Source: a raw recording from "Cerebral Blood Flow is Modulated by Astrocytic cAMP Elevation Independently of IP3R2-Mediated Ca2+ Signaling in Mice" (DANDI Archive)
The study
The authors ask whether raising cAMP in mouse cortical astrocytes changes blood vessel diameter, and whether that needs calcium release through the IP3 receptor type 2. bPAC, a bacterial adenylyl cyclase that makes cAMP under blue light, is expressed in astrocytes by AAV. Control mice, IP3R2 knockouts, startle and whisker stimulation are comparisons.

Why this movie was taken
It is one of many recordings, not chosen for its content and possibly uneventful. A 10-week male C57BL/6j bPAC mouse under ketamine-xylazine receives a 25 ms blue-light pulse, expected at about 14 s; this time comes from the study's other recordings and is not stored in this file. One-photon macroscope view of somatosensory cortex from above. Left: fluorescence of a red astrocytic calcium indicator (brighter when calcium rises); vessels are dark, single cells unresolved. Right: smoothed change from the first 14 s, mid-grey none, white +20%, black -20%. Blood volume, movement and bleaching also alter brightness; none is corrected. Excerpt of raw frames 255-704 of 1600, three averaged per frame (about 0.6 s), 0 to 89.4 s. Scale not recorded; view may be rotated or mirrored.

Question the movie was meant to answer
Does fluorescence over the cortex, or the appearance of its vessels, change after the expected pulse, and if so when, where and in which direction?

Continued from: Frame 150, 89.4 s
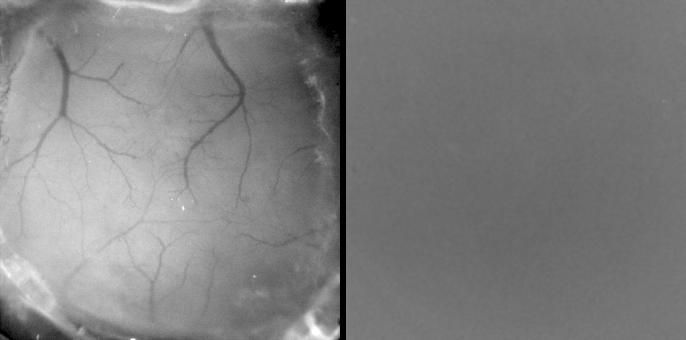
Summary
Cortical astrocytes tile the tissue and contact synapses and vessels, so a shared calcium signal could link neuromodulation to blood flow. Here blue light should make bPAC produce cAMP in them, while the red indicator pools calcium from many unresolved cells. The population was quiet until about 16 s. It then rose together: about 3% above baseline by 17.4 s, 10-11% at 19.2 s and a peak near 17% at about 22-23 s. Several sites in the central cortex merged and the flanks joined, suggesting a common drive with uneven sensitivity. Clearance then outpaced delivery, first at the centre and 1-2 s later on the flanks, leaving 9-10% at 27.0 s and almost nothing by 32.4 s. Fluorescence dipped below baseline by 34.8 s, reached about 3% down by 41 s and stayed there, with a small even drift to about 3.5% by 89.4 s. No second rise occurred, and the large pial vessels kept their width to within about 1%.

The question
The movie answers this partly. For fluorescence the answer is clear: it rises over the central cortex about 2-3 s after the expected pulse, peaks near 22-23 s, and reverses into a small lasting deficit. The frames at 0.0, 19.2, 27.0, 34.8 and 89.4 s show this sequence. For vessels, no calibre change is resolved. Thin dark lines along them at 20.4-25.8 s, and faint light lines later, follow the rise and fall of the surrounding tissue while the vessels' width stays the same, so they mark blood that lacks indicator; small or deeper dilation is not excluded. A control mouse given the same pulse (rec_16130011) shows no rise, only slow dimming, while four other bPAC recordings from this study show the same rise and undershoot. This supports bPAC as the cause. Because pulse time is not stored and no IP3R2 knockout was compared, the movie cannot show that IP3R2 supplied the calcium.

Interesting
First, astrocytes do not all respond and recover together. The centre reaches half of its rise at about 18.7 s and half of its decay at about 27.2 s; the outer flank beside one large tree does so near 19.7 and 28.7 s. From 24.6 s the strongest signal lies among that tree's terminal branches. Weaker drive, slower release or cell-to-cell spread could explain it. Sure of the timing, unsure why; map onset and half-decay over repeated pulses, with haemoglobin correction.

Second, the rise steepened until about 19.8 s, long after a brief pulse. In neurons the cAMP response to a brief bPAC pulse peaks within about 1-2 s (PMC8522238), so slow downstream steps, such as IP3 receptors sensitised by cAMP and PKA (PMC5471599) or calcium-induced release, may set the pace more than cAMP build-up. Sure of the timing, unsure of the mechanism; image cAMP and calcium together, vary pulse strength, and block PKA or SERCA.

Third, the deficit mirrors the calcium rise, about a sixth of it place by place, and outlasts it by a minute. The control mouse lacks it, so bleaching alone is unlikely; slow store refilling or extra capillary blood could explain it. A later even dimming probably is bleaching or illumination. Sure it occurred, unsure why; use a calcium-insensitive red protein and haemoglobin imaging.

